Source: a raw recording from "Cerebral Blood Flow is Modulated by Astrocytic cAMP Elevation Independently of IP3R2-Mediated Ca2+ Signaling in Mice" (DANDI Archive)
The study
The authors ask whether a rise in astrocyte cAMP changes blood vessel diameter in mouse cortex, and whether this needs calcium release through IP3 receptor type 2. They use bPAC, a bacterial enzyme that makes cAMP under blue light, expressed in astrocytes by AAV.

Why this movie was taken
It is one of many recordings, from the control group compared with bPAC mice; it was not chosen for what it shows. The mouse is a male C57BL/6j, 10 weeks old, under ketamine-xylazine. Somatosensory cortex is viewed from above with a one-photon macroscope. Left: fluorescence of a red astrocyte calcium indicator, brighter when calcium rises; vessels are dark and single cells are not resolved. Right: smoothed brightness change from the first 14 s (mid-grey none, white brighter, black dimmer; range ±20%). Blue light is on from 14.2 to 15.2 s; the even flash then is light leaking into the camera. The clip runs 0 to 89.4 s, 150 frames 0.6 s apart, each averaging three raw frames; it is an excerpt of a longer recording. Scale unknown. Blood volume, movement and bleaching also alter brightness; motion and bleaching are uncorrected.

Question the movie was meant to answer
Does the astrocyte calcium signal or the appearance of the vessels change after blue light in a control mouse, and if so when and where?

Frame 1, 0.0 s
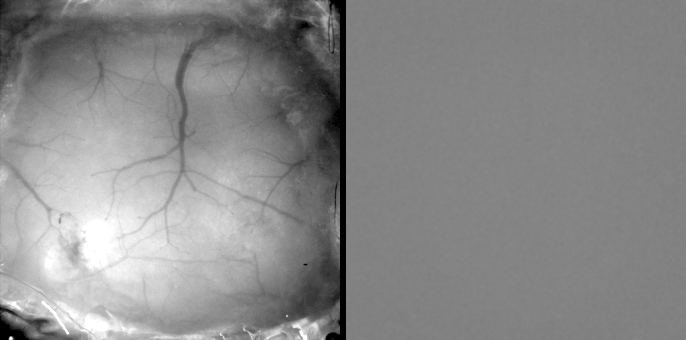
Astrocytes fill this patch of somatosensory cortex, their fine processes contacting synapses and their endfeet wrapping the vessels. They carry a red calcium indicator, so the glow pools resting calcium and indicator amount from many unresolved cells. It is strongest around a small, dark, irregular patch near one edge of the window, probably an AAV injection site with dense expression, though local injury could contribute. Surface vessels look dark because haemoglobin absorbs light and blood carries no indicator; a large trunk divides into finer branches across the cortex, but this image alone does not establish whether it is an artery or a vein.

In other work, astrocyte calcium rises when noradrenaline and other transmitters act through Gq receptors, and IP3 receptor type 2 releases calcium from the endoplasmic reticulum. Ketamine-xylazine generally dampens such activity. Astrocytes can also release signals that relax or constrict vascular smooth muscle. The study uses bPAC to raise cAMP and test that link; this control should show what blue light does without bPAC-driven cAMP.

The tissue is now in its pre-light baseline: the change map is almost uniformly mid-grey, so no regional calcium rise or blood-volume shift stands out, and the vessel tree is sharp and continuous.

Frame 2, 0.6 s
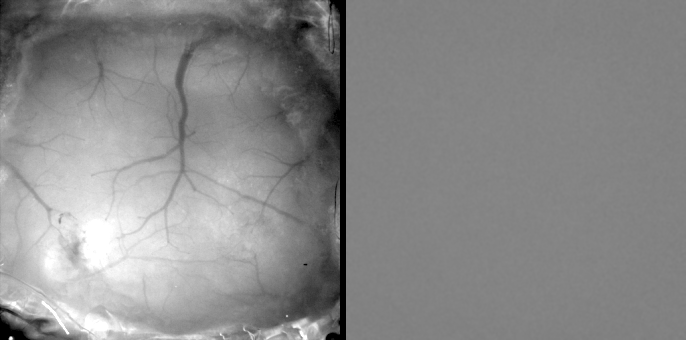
The astrocyte population stays at its resting calcium level over this 0.6 s: the change map remains even mid-grey, including around the brightly expressing patch, with no local rise standing above the fine noise. The trunk and its branches keep the same course and apparent width, so the vessels show no visible dilation or constriction.

That quiet is informative only up to a point. In other work, population-wide astrocyte calcium rises take seconds to build, and arteriolar tone drifts over roughly ten seconds, so two neighbouring frames could miss either. Small calcium events confined to single processes or endfeet would also be averaged away here, because each point pools many cells. Anaesthesia probably helps keep the network calm by reducing noradrenaline release, but this movie cannot test that.

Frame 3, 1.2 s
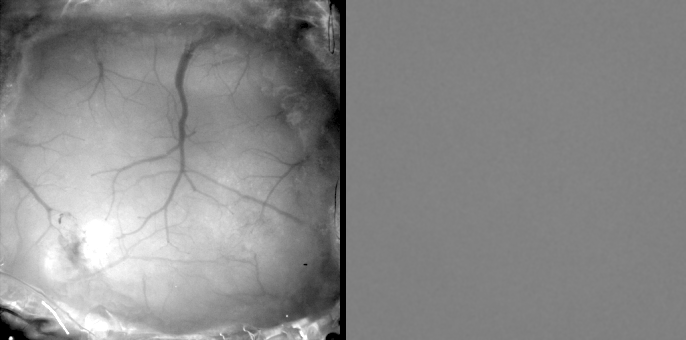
The astrocytes and vessels remain at their pre-light baseline. No patch of cortex brightens or dims on the change map, including around the densely expressing site, and the trunk and its branches keep their course and apparent width. The map's overall grey differs only marginally from the previous frame, evenly and without following any vessel, so it gives no evidence of a calcium or blood-volume event.

The vessels are not necessarily still. Under ketamine-xylazine a mouse's heart usually beats several times a second, so each 0.6 s average probably blends more than one beat and hides much of the arterial pulsation. A slower, sustained change in smooth-muscle tone would survive that averaging, but none is visible so far.

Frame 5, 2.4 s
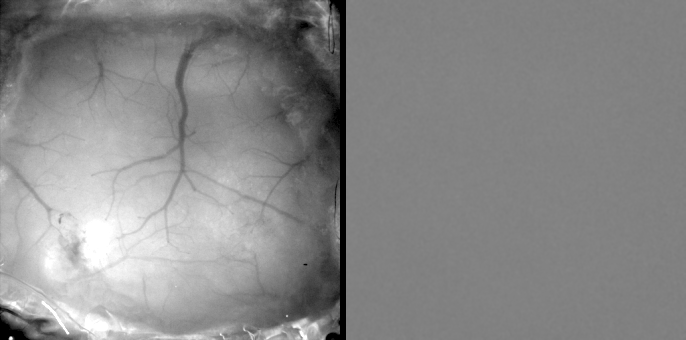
The astrocytes hold their resting calcium through 2.4 s, and the vessels keep their calibre. The change map stays even mid-grey with only fine-grained noise, and neither the densely expressing site nor the cortex along the trunk and branches departs from it.

The absence of any vessel-shaped pattern on the map says something about the blood as well as the astrocytes. If a surface vessel widened or the brain shifted sideways, its dark, absorbing edge would move over glowing tissue and leave a streak along its course; none appears, so calibre and position are steady within what this smoothed map can resolve. A very small change in arteriolar tone could still be hidden. Steady calcium here probably reflects balanced leak, pumping and store refilling in the astrocytes rather than inactivity, although pooled fluorescence cannot show those fluxes.

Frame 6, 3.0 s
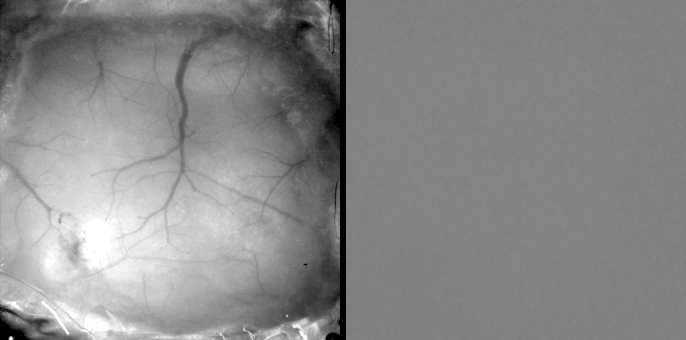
The astrocytes and vessels show no visible change through 3.0 s. Even where the two change maps differ most, over the trunk and the cortex beside it, there is only fine noise that follows no vessel, so neither a calcium rise nor a shift in blood volume can be read from it.

Three seconds of quiet begins to argue against a large, synchronous astrocyte calcium surge under way at the start of the recording, since in other work such surges take a few seconds to build across the cortex. It does not yet rule out slow vasomotion, the rhythmic contraction of arteriolar smooth muscle at around 0.1 Hz, because one cycle would outlast what has been seen so far. The rest of the pre-light period should be long enough to show one cycle, if it is large enough to register on this map.

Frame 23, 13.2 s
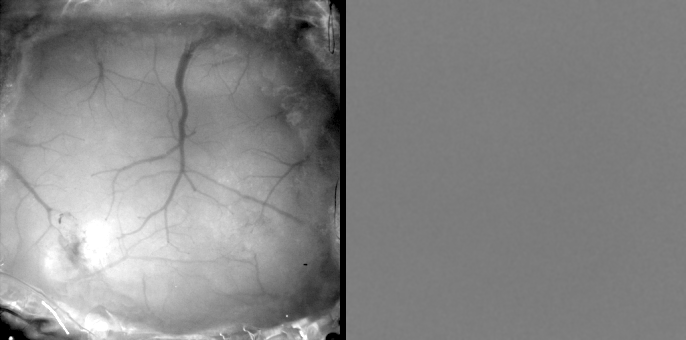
The astrocytes reach the end of the pre-light period without a regional calcium rise, and the trunk and branches keep their course and apparent width. The change map has become very slightly darker since 3.0 s, by roughly one percent over the central cortex and less than half as much along the upper edge. Because the reference is the mean of the first 14 s, a slow, steady decline would place early frames just above it and late ones just below. Gradual bleaching of the indicator is the likeliest cause, since it would be strongest where excitation light and indicator are plentiful; a small fall in calcium or rise in blood volume cannot be excluded.

The trunk fades with the tissue beside it to within about 0.1%, and its width holds within about half a percent, so nothing here supports large vasomotion, though weak oscillations could be hidden. Blue light arrives about a second from now, so a later response must stand out from this faint downward drift, which is already uneven across the cortex.

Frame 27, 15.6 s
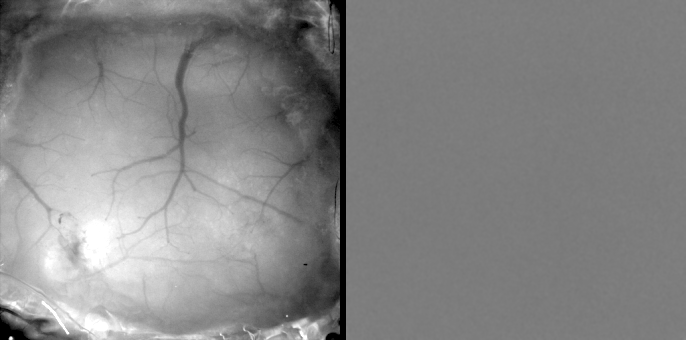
The astrocytes show no calcium rise outlasting the blue light, and the vessels keep their course and apparent width. While the light was on the whole window brightened by about 9%, proportionally most at the dim rim and in a few bright specks, because a similar amount of light was added almost everywhere. The densely expressing halo showed no clear extra gain, although it is too bright on display for an exact figure. By 15.6 s, about 0.4 s after the light ended, the cortex was within about 0.1% of its level just before the pulse. Light leak explains that timing and layout; an astrocyte calcium surge would usually outlast so brief a pulse, though a small response during it could be masked.

The quick return also argues against lasting photoactivation of the indicator. In other work blue light makes R-GECO1 glow without a calcium change, and the effect halves in roughly 0.6 to 0.9 s (PMC3586699), so a sizeable one should still show now, above all where expression is dense.

It is too early to call the tissue unresponsive. Store-released calcium could build over the next seconds. Arterioles could respond too: in mice without light-sensitive proteins, blue light can relax arteriolar muscle directly, including under ketamine-xylazine (PMC5290324).

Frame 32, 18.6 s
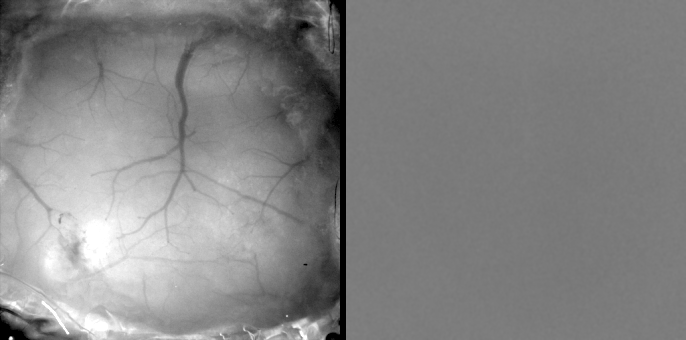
The astrocytes show no visible calcium rise in the 3.4 s after the blue light, and the trunk and branches keep their course and apparent width. The central cortex lies only about 0.3% below its level at 13.2 s, with no edge or spreading front, and the dimming continues the earlier downward drift, so bleaching remains the likeliest cause, although a slight rise in blood volume, which would absorb more of the glow, could contribute.

Averaged over the last three seconds, the trunk has dimmed about 0.2% less than the tissue beside it, whereas the two matched before the light. The difference is too small to see in a single map and the trunk's width is unchanged, so it is not good evidence of constriction. Dilation would have darkened the vessel instead.

In other work, Gq-driven release from astrocyte stores often becomes visible within a few seconds of a strong stimulus. In a bPAC mouse from this dataset the same signal climbed by about 70% within 2 to 3 s of a shorter pulse, so a large, prompt response to light alone now looks unlikely here. Slower effects remain open: cortical arterioles can take several more seconds to reach full dilation, and small ones could be lost in this smoothed map.

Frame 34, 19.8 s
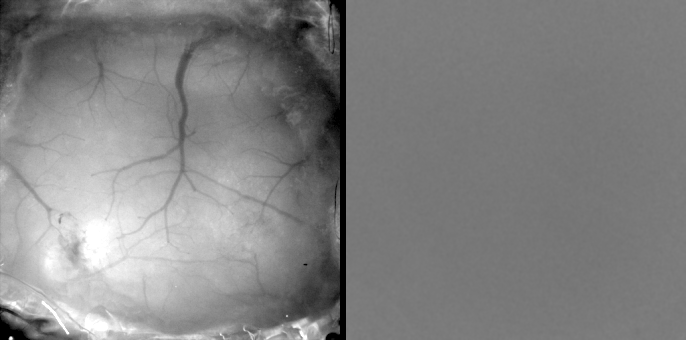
The astrocytes still show no calcium rise 4.6 s after the blue light, and the trunk and branches keep their course and apparent width. The change map dips by about 0.3% from the previous frame, well under the few percent expected of a clear regional response. The dip reaches even the rim beyond the vessel tree, and it is less than twice the usual frame-to-frame flicker, so it probably reflects illumination, detection or a breath rather than astrocytes.

Beneath that flicker, the dimming is deeper over the central and lower cortex, at just over 1%, than along the upper edge, at about 0.5%. The cortex was already fading in this proportion before the light, so the unevenness needs no response to explain it: bleaching is fastest where excitation is strongest, and the rim may glow partly from material that does not bleach. A small rise in blood volume through unresolved capillaries and arterioles, or a slight fall in astrocyte calcium, could add to it, but nothing yet ties the dimming to the light.

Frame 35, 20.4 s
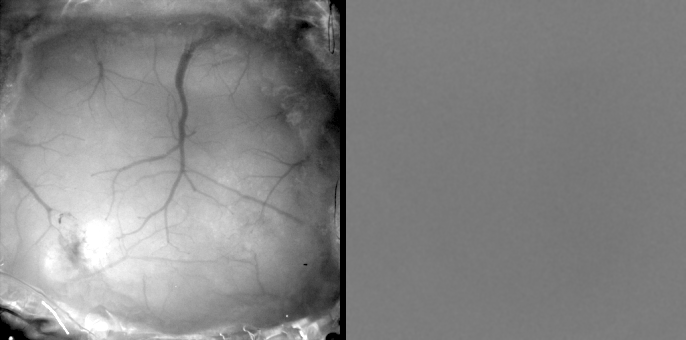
The astrocytes and vessels show no visible response 5.2 s after the blue light: no patch of cortex brightens clearly, and the trunk and branches keep their course and apparent width. The dip of the previous frame has partly or fully reversed. The whole window is 0.1 to 0.4% brighter, more on the side of the densely expressing site than over the opposite side, but also along the upper edge and at the rim beyond the vessel tree.

Bleaching cannot reverse, and a brightening shared with the rim points to fluctuation in illumination or detection more than to astrocyte calcium; breathing, sampled too slowly to follow, could add a little by shifting blood or focus. The reversal weakens the idea of a steadily growing rise in blood volume after the light, without excluding a slower one.

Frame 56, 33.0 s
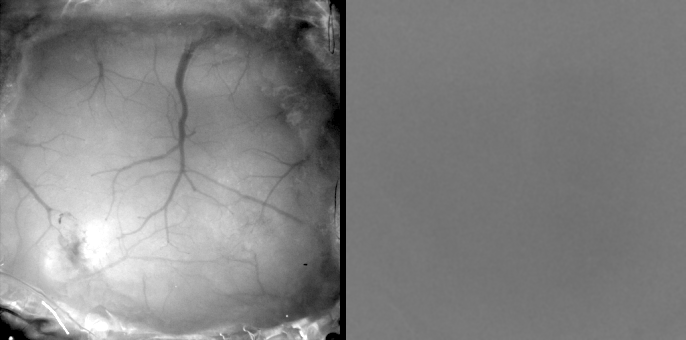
The astrocytes show no visible calcium rise by 33.0 s, nearly 18 s after the blue light, and the trunk and branches keep their course and apparent width. The change map has dimmed by only about another percent since 20.4 s, mostly over the central cortex and the side away from the densely expressing site, and less along the upper edge. This is the pattern the fade already had before the light, so bleaching under uneven illumination remains the likeliest cause. A slight rise in capillary blood volume or fall in astrocyte calcium remains possible.

A faint paler line now marks the trunk, at the limit of visibility in single maps but present throughout the last several seconds: the trunk has dimmed about 0.25 to 0.35% less than the tissue beside it. Its width has not changed by even one percent, so this is weak evidence of constriction, and it is opposite to what dilation would produce. In other work arterioles under ketamine-xylazine dilated by about a quarter to focused blue light (PMC5290324). A change of that size in these larger vessels would be obvious; one in unresolved arterioles could be missed.

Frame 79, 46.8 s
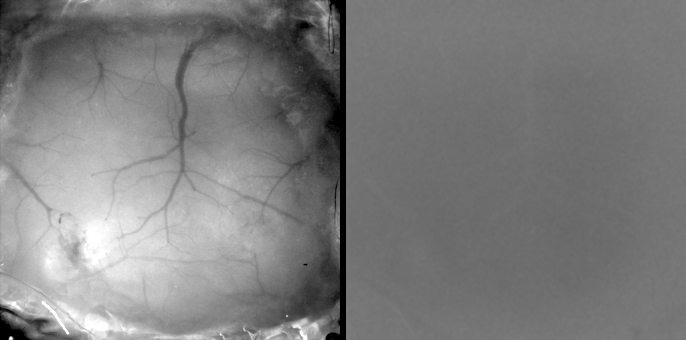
The astrocytes still show no calcium rise 31.6 s after the blue light. The change map has dimmed by roughly another percent since 33.0 s, again most over the central cortex and least along the upper edge, so the slow fade continues, most likely indicator bleaching.

The faint paler line is now steadier along the trunk and, more weakly, the vessel near the densely expressing site. These vessels still lie below their pre-light level; they have dimmed less than the tissue, by about 0.4% along the trunk. That could mean slight narrowing or less absorbing blood, but the trunk's width has not measurably changed. The cortex has stayed in place to within about a hundredth of a pixel, so sideways movement is an unlikely cause. Light reaching the camera over a vessel may also include more non-bleaching background, so bleaching would dim it proportionally less. Similar paleness at the dark injection patch and along a line near the window rim favours that explanation over constriction. The paleness has grown gradually since soon after the light, alongside a fade that began before it, so the timing alone cannot tie it to the pulse.

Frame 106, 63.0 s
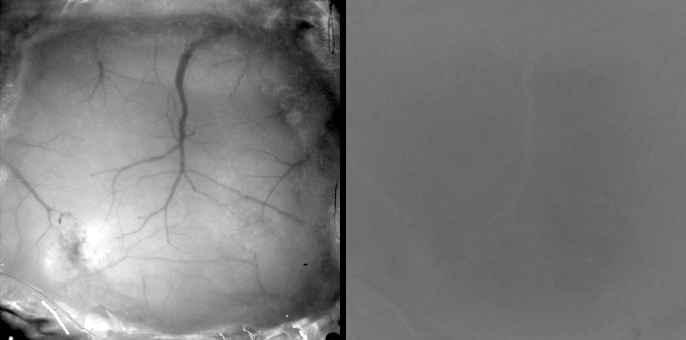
The astrocytes still show no regional calcium rise by 63.0 s, nearly 48 s after the blue light. The change map has dimmed by up to about another percent since 46.8 s, again most over the central cortex, so slow indicator bleaching remains the likeliest cause. The fade slowed for several seconds and then quickened again, but the window rim shows a similar slow undulation, which points to illumination at least as much as to the tissue.

The paler line along the trunk now extends into its main lower branches. These vessels still lie below their pre-light brightness; they have dimmed less than the tissue around them, by about 0.5% for the trunk and 0.3% for the branches. Non-bleaching background over vessels would give such a contrast. It does not fit perfectly: each percent of tissue fade since the light has brought roughly twice as much contrast as before it, so a small vascular contribution may be added.

Dilation of these vessels should have darkened them relative to tissue, so it is not supported. The trunk looks perhaps one percent narrower than at the start, at the limit of what can be measured, so slight constriction or less absorbing blood remains possible without being shown.

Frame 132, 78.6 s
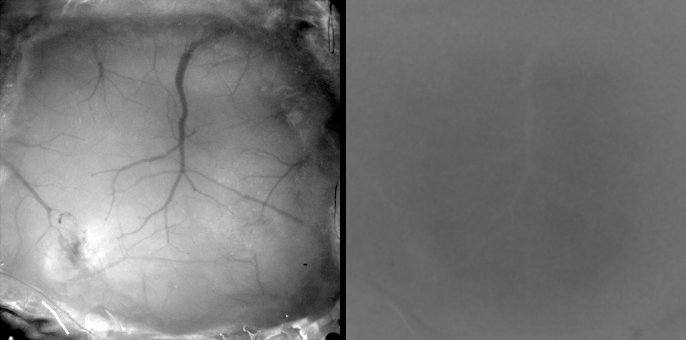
The astrocytes show no regional calcium rise by 78.6 s, about 63 s after the blue light. The change map has dimmed by a little over one percent since 63.0 s, again most over the central cortex, in keeping with slow bleaching of the indicator.

The densely expressing site is not one unit. Its bright halo has faded by about 5.4%, as much as the central cortex, so the most strongly labelled astrocytes give no sign of a calcium rise offsetting the fade. The dark patch inside it and the tissue on its rim side have faded less, by about 4% and 3.4%, and make the soft paler band. Non-bleaching glow from injured tissue, or weaker illumination toward the rim, would explain that.

The paler lines also reach the trunk's side branch toward that site. The trunk has now dimmed about 0.75% less than the tissue beside it, and no vessel has visibly changed width. This spread along the tree still fits growing contrast between bleaching tissue and less-affected vessels; slight constriction or less absorbing blood cannot be excluded. Neither change is tied to the light by an abrupt onset.

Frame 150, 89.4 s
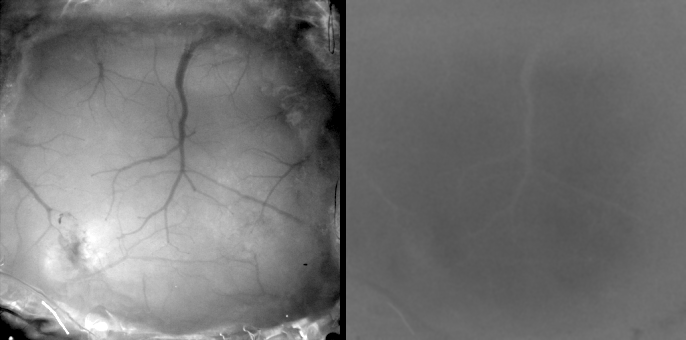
The astrocytes end the clip without a regional calcium rise, 74 s after the blue light. The central cortex has dimmed by about another 0.6% since 78.6 s, close to its earlier pace, so slow bleaching of the indicator remains the likeliest cause.

The paler lines now trace the trunk, its lower branches and the vessel toward the densely expressing site more completely, still below their pre-light brightness. The trunk has dimmed about 0.9% less than the tissue beside it, against 0.75% at 78.6 s. Frame-to-frame flicker in this contrast is only a few hundredths of a percent, so the gain is mostly real. The trunk's apparent width has shrunk by about 1.5% over the clip, too little to see, and lower contrast at its edges could produce it. Slight constriction or less absorbing blood stays possible.

The overall brightness also flickers about every 1.5 s, in the rim as well as the cortex, which suggests illumination or breathing sampled too slowly to follow.

For this control, light alone produced no visible lasting calcium surge or dilation. Small, single-cell or flash-masked responses could be missed, and one recording cannot speak for the group.

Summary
Astrocytes wrap cortical vessels with their endfeet, and in other work their calcium and cAMP signals can influence vascular smooth muscle. Here the pooled calcium indicator glows across somatosensory cortex, while blood darkens the vessels by absorbing light. From 0 to 14 s the tissue is quiet apart from a faint fade, about 1% over central cortex and half that at the upper edge. Blue light at 14.2–15.2 s brightens the whole window by about 9%, mostly through light leak, and the signal is back within about 0.1% of its earlier level by 15.6 s. No regional calcium rise follows. The fade continues with the same spatial pattern and no bend at the light, reaching about 6% below baseline over central cortex by 89.4 s. Indicator bleaching is the likeliest cause, though falling calcium or rising blood volume could contribute, and a slow undulation shared with the rim points to illumination. The vessels dim less than the tissue: the trunk by about 0.2% soon after the light, visible as a pale line from about 30 s and along the tree by 89.4 s, when the trunk's difference is about 0.9%.

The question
Partly answered. There is no astrocyte calcium rise attributable to blue light; after the slow fade is removed, no region departs from the rest by more than about 0.35%, and such departures are brief. A bPAC mouse from the same dataset rose by about 70% within 2 to 3 s of a shorter pulse. There is no dilation: the trunk's width stays within 1% of its pre-light value for the first 35 s after the light, whereas blue light dilated arterioles by about a quarter in mice without light-sensitive proteins under the same type of anaesthesia (PMC5290324). Later the trunk appears about 1.5% narrower, too little to see and not secure as constriction. The main vessel-associated change is relative paleness. It grows gradually over a fade that began before the light, but gains more per percent of fade after the light than before, so a small vascular part cannot be excluded. Whether the trunk is an artery or a vein is not established, and unresolved arterioles, single cells or flash-masked responses could be missed. Without a no-light run the movie cannot establish that light has no effect.

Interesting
First, the vessel tree fades less than the surrounding tissue, clearest at 89.4 s. Vessels also pale, more weakly, in two other control recordings of this mouse and two of other mice, so bleaching over non-bleaching background is probable; slight constriction or less absorbing blood is possible. I am confident of the pattern, not its cause. A no-light run, with vessel diameters measured using an intravascular dye and reflectance imaging, would separate these.

Second, the densely expressing site behaves as two tissues. Its bright halo fades by about 6%, like central cortex, while the dark patch inside it fades by under 5%. Injured autofluorescent tissue that does not bleach is a moderately plausible cause of the patch's slower fade; weaker excitation is another, and a calcium rise is unlikely. Mapping illumination and staining for GFAP and microglia would help.

Third, no regional astrocyte surge or measurable vasomotion near 0.1 Hz appears over nearly 90 s. Ketamine-xylazine may suppress both, a moderately plausible guess, since weak or local activity would be invisible here. Imaging the same mouse awake, with two-photon resolution and a noradrenaline sensor, would test it.

